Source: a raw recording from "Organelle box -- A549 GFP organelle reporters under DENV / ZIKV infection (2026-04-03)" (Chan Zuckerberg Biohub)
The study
Live A549 human lung adenocarcinoma cells, each well carrying one GFP-tagged organelle marker, were imaged in 3D every 6 h on a spinning-disk confocal, either uninfected (two wells) or infected with dengue or Zika virus.

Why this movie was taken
It is one of 16 uninfected control fields for this marker (wells A2 and B2), to set beside 9 dengue and 9 Zika fields. This field is from well B2; no virus was added. Left panel: GFP-tagged NCLN, a marker for endoplasmic reticulum, as a maximum projection that may not span the whole cell depth, reduced in size, gamma 0.7; the brightest parts can saturate. Right panel: label-free phase of the same field, one plane, reconstructed from brightfield. 0.352 µm per pixel. Only 4 frames, at 0, 6, 12 and 18 h after the first frame, so cells can move, divide or detach unseen between frames. Contrast is fixed; bleaching, drift and focus are uncorrected. No channel marks the nucleus or infection. Fields of one well may overlap and are not independent replicates. The field was not chosen for what it shows and may be uneventful.

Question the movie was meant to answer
Without virus, what do the NCLN-GFP signal, cell shape and cell number do over 18 h, as a baseline for the infected wells?

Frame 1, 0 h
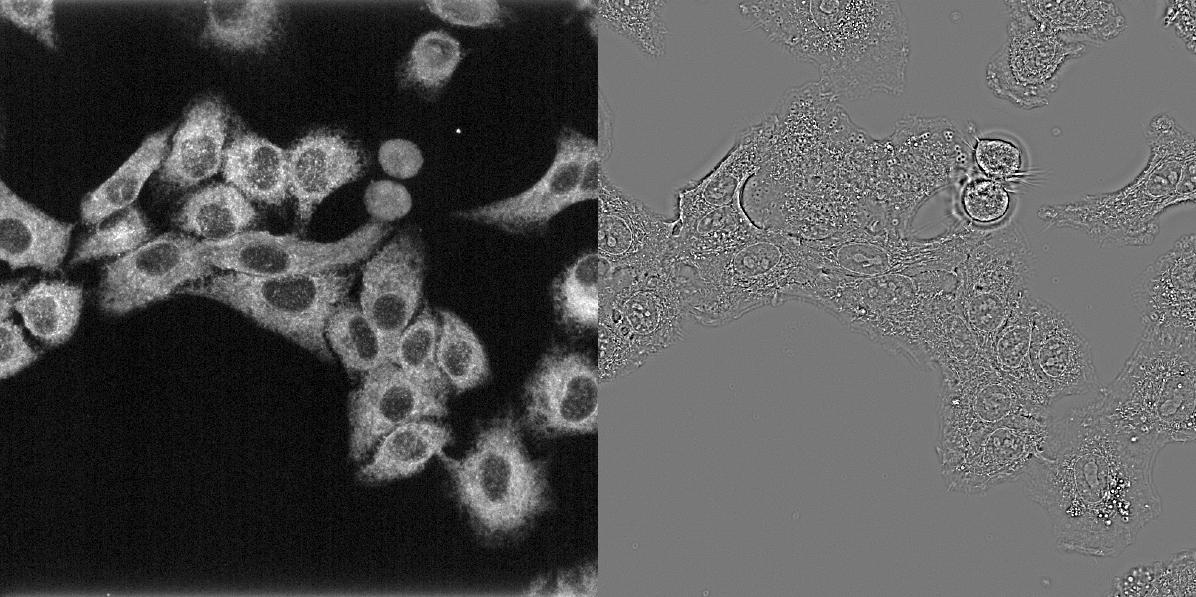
These A549 lung epithelial cells report their endoplasmic reticulum through GFP-tagged NCLN (nicalin), an ER membrane protein. Other work places nicalin with NOMO and TMEM147 beside the Sec61 translocon, where ribosomes insert multi-spanning proteins into the membrane (PMC9630114). Dengue and Zika make their polyproteins at the same membrane, where other work shows they need Sec61 and the separate EMC insertase (PMC6756788), and they remodel ER into replication sites; whether they need nicalin itself is not shown there. These virus-free cells therefore show how much the ER, cell shape and cell number change without virus.

At the start most cells are in interphase, spread and joined in an irregular colony with open ground to migrate or divide into. Their ER fills the cytoplasm around a dark nucleus, densest nearby and thinning outward; phase shows thin lamellae extending beyond the visible ER. One cell beyond the gap already packs ER nearly three times as bright as the typical level against one side of its nucleus. Speckles over some nuclei are probably ER or nuclear envelope above or below, merged by projection.

Two touching round cells at the colony edge show even NCLN signal with no nuclear void. Similar in size and trailing what look like retraction fibres, they are probably sisters finishing mitosis, before nuclei and flat shape return; two rounded, detaching cells remain possible. One spread cell holds a cluster of refractile granules, perhaps lipid droplets or vacuoles, so even uninfected cells differ.

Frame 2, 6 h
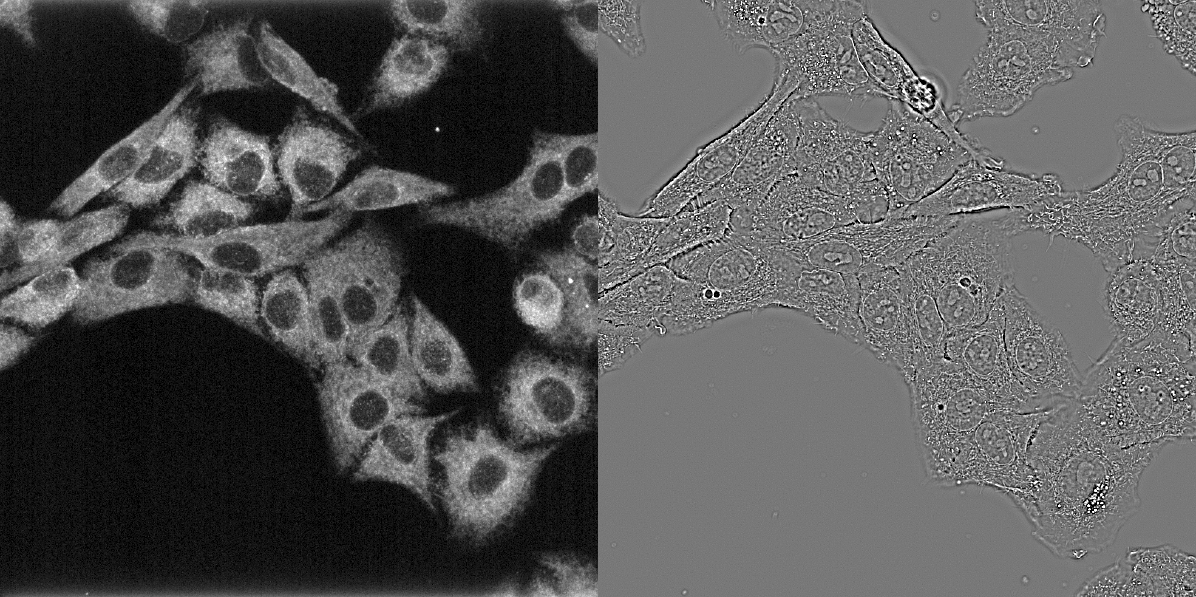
The two round cells have gone, and two slender, spread cells now lie nearby: one reaching toward the cell across the gap, the other angled along the colony's upper edge. They are probably the sisters, which supports mitotic exit over detachment, although six unseen hours leave their identity unproven. Each has a nuclear void within NCLN-positive cytoplasm, as expected if the ER reorganised around a re-formed nucleus while adhesions flattened the cell. The upper one carries a granular, refractile round body with little NCLN signal, perhaps a bleb or attached debris.

Neighbours also migrate and reshape: the cell across the gap has broadened its protrusion, and phase shows its thin margin meeting the colony. In most cells ER remains perinuclear and thins outward, at a typical brightness about a tenth lower than at 0 h, which spreading or bleaching could explain. A compact cell on the far side of the gap is the exception, with ER about 2.6 times the typical level against one side of its nucleus; it may be the cell that already showed this at 0 h. One spread cell now has small NCLN-free holes beside its nucleus, matching refractile rings in phase, probably vacuoles or lipid droplets excluding ER. Such local ER gaps, and such dense one-sided ER, therefore occur without virus.

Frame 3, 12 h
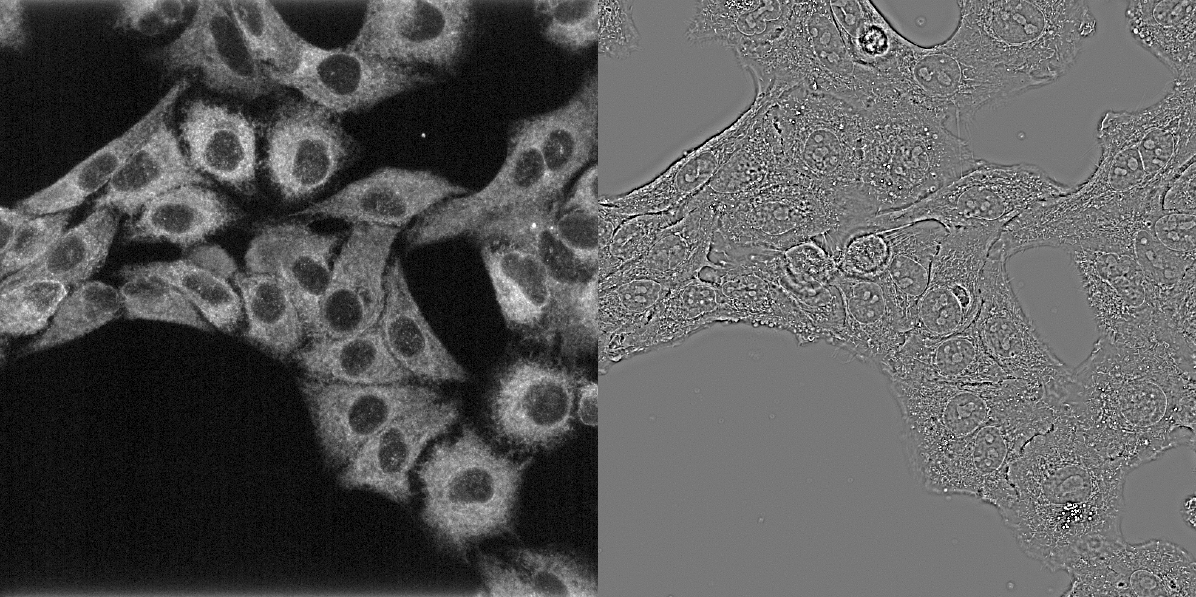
Another cell has probably divided in the middle of the colony. The elongated cell that lay there at 6 h, with a clear nuclear void, is gone, and two similar round cells close together occupy its place in phase. Both show even NCLN signal near the typical level without a nuclear void, as expected when mitosis disperses the nuclear envelope into the ER. Rounded cells are thicker and might be expected to look brighter, so the projection may miss their upper parts. They are probably sisters in late mitosis, although the division went unseen and rounding before detachment remains possible.

Around them the sheet keeps knitting together. The slender bridging cell has broadened, its ER now running alongside that of the cell across the gap, and spread cells have joined across the upper opening. The granular, refractile body still sits on a cell at the upper edge. The cell with perinuclear ER holes has narrowed but still has them, beside a larger refractile inclusion, so they persist without virus. Most other cells keep graded perinuclear NCLN, but a cell bordering the far side of the gap again packs ER about twice as bright as the typical level against one side of its nucleus, so this polarity recurs at each time point so far.

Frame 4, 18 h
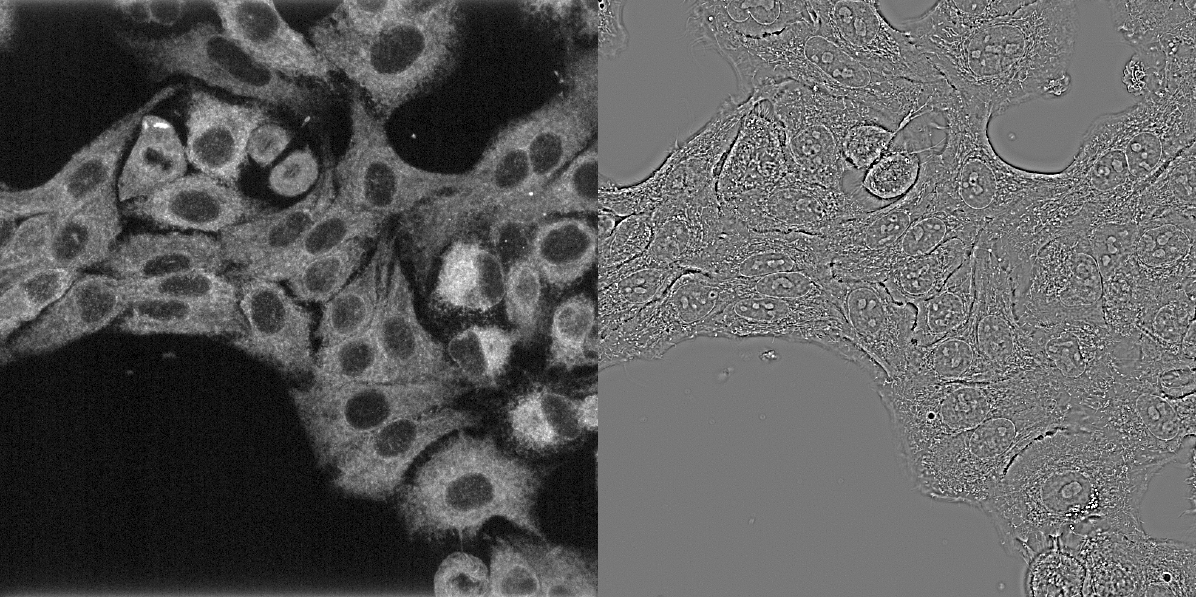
Division and migration keep filling the colony's gaps. At the site of the 12 h round pair, spread cells now show nuclear voids, supporting mitotic exit over detachment, although the sisters cannot be traced individually. A new round pair lies where a spread cell sat below the upper opening. NCLN fills both cells around small, dim centres, probably compact chromatin or re-forming nuclei excluding ER, so they are likely late-mitotic sisters.

A nearby cell has probably just entered mitosis: it has pulled in its edges, phase shows no nuclear outline, and its ER surrounds a narrow void of about 11 by 4 µm, as a metaphase plate would leave, where a neighbour's nucleus measures about 16 by 10 µm. A shrunken, dying nucleus is the alternative, and the very bright ER cap at one end of the cell is unexplained. A rounded cell at the lower edge, with a small irregular void, may also be dividing.

The bridging cell has spread to meet the upper cells, and phase shows lamellae covering most of the gap beside it, where NCLN remains sparse.

At least three cells around that gap now pack ER two to three times the typical brightness against one side of an off-centre nucleus, a pattern single cells there showed in every earlier frame. The dense side faces the gap in some and away from it in another, which argues against simple polarised migration; thicker cytoplasm could explain it. For the infected wells, this matters: strong one-sided perinuclear NCLN occurs without virus. The cell with perinuclear holes is no longer identifiable.

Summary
NCLN-GFP marks the ER, where nicalin sits beside the translocon in other work (PMC9630114). In these virus-free A549 cells, the ER fills the cytoplasm around each nucleus and thins toward flat lamellae. Growth and migration reorganise it. At 0 h two round cells lacked a nuclear void; by 6 h two slender, nucleated cells lay nearby, consistent with sisters leaving mitosis and spreading. At 12 h another round pair occupied the middle of the colony, and by 18 h only spread, nucleated cells lay there. A third pair then appeared below the upper opening, with small dim centres suggesting re-forming nuclei, and a nearby cell showed a narrow plate-like void suggesting metaphase. No division was caught directly. Meanwhile one cell bridged the gap from 6 h, neighbours joined across the upper opening by 12 h, and lamellae covered most of the remaining gap by 18 h. The large lower open area stayed largely uncolonised: after allowing for field drift, its upper margin advanced only about 11 µm and its side margin hardly moved. Single cells at the gap held strikingly one-sided ER from the first frame, and at least three did so at 18 h.

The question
The movie answers partly. Median NCLN signal over the ER fell about 17% in 18 h while the ER-covered area rose from about a third to just over half of the field. Thinner, more spread cells or bleaching could both cause this, and ER signal also fell in four other fields, infected or not, so a modest decline alone says nothing about virus. Cells spread, elongated and joined, with rounded cells at 0, 12 and 18 h. By eye, about 30 cells, including those cut by the edges, became about 45. The field drifted about 16 µm, bringing in cells along one side; on the ground seen throughout, roughly 28 became about 40, so division probably contributed, with migration. No clear wave of detachment or death appeared. One field, six-hour gaps, uncorrected bleaching and focus, and possible saturation prevent firm rates or intensity changes. Infected fields should be compared with all uninfected controls, excluding or separately scoring rounded cells.

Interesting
1. Cells around the closing gap hold ER two to three times the typical brightness against one side of the nucleus: one in each frame to 12 h, at least three at 18 h. A dengue field of this marker shows it too, so it is not by itself a sign of infection. The dense side does not consistently face the gap, which weakens polarised migration; crowding, stress or local thickness remain. The pattern is clear, its cause uncertain. Full z-stacks, with Golgi, centrosome and ER-stress markers, would separate these.

2. One cell keeps a refractile granule cluster beside its nucleus in all four frames, while moving little and retaining spread ER. The granules could be lipid droplets, lysosomes or lamellar-body-like organelles. Persistence is fairly sure, identity unknown. BODIPY, LysoTracker or electron microscopy would identify them.

3. Two nuclei stay close together, without an obvious boundary between them, in the cell across the upper gap, most clearly from 6 to 18 h. It may be binucleate after failed cytokinesis, or two tightly apposed cells. Confidence is low to moderate. Membrane and DNA dyes would decide, and frequent imaging could reveal how the pair arose.

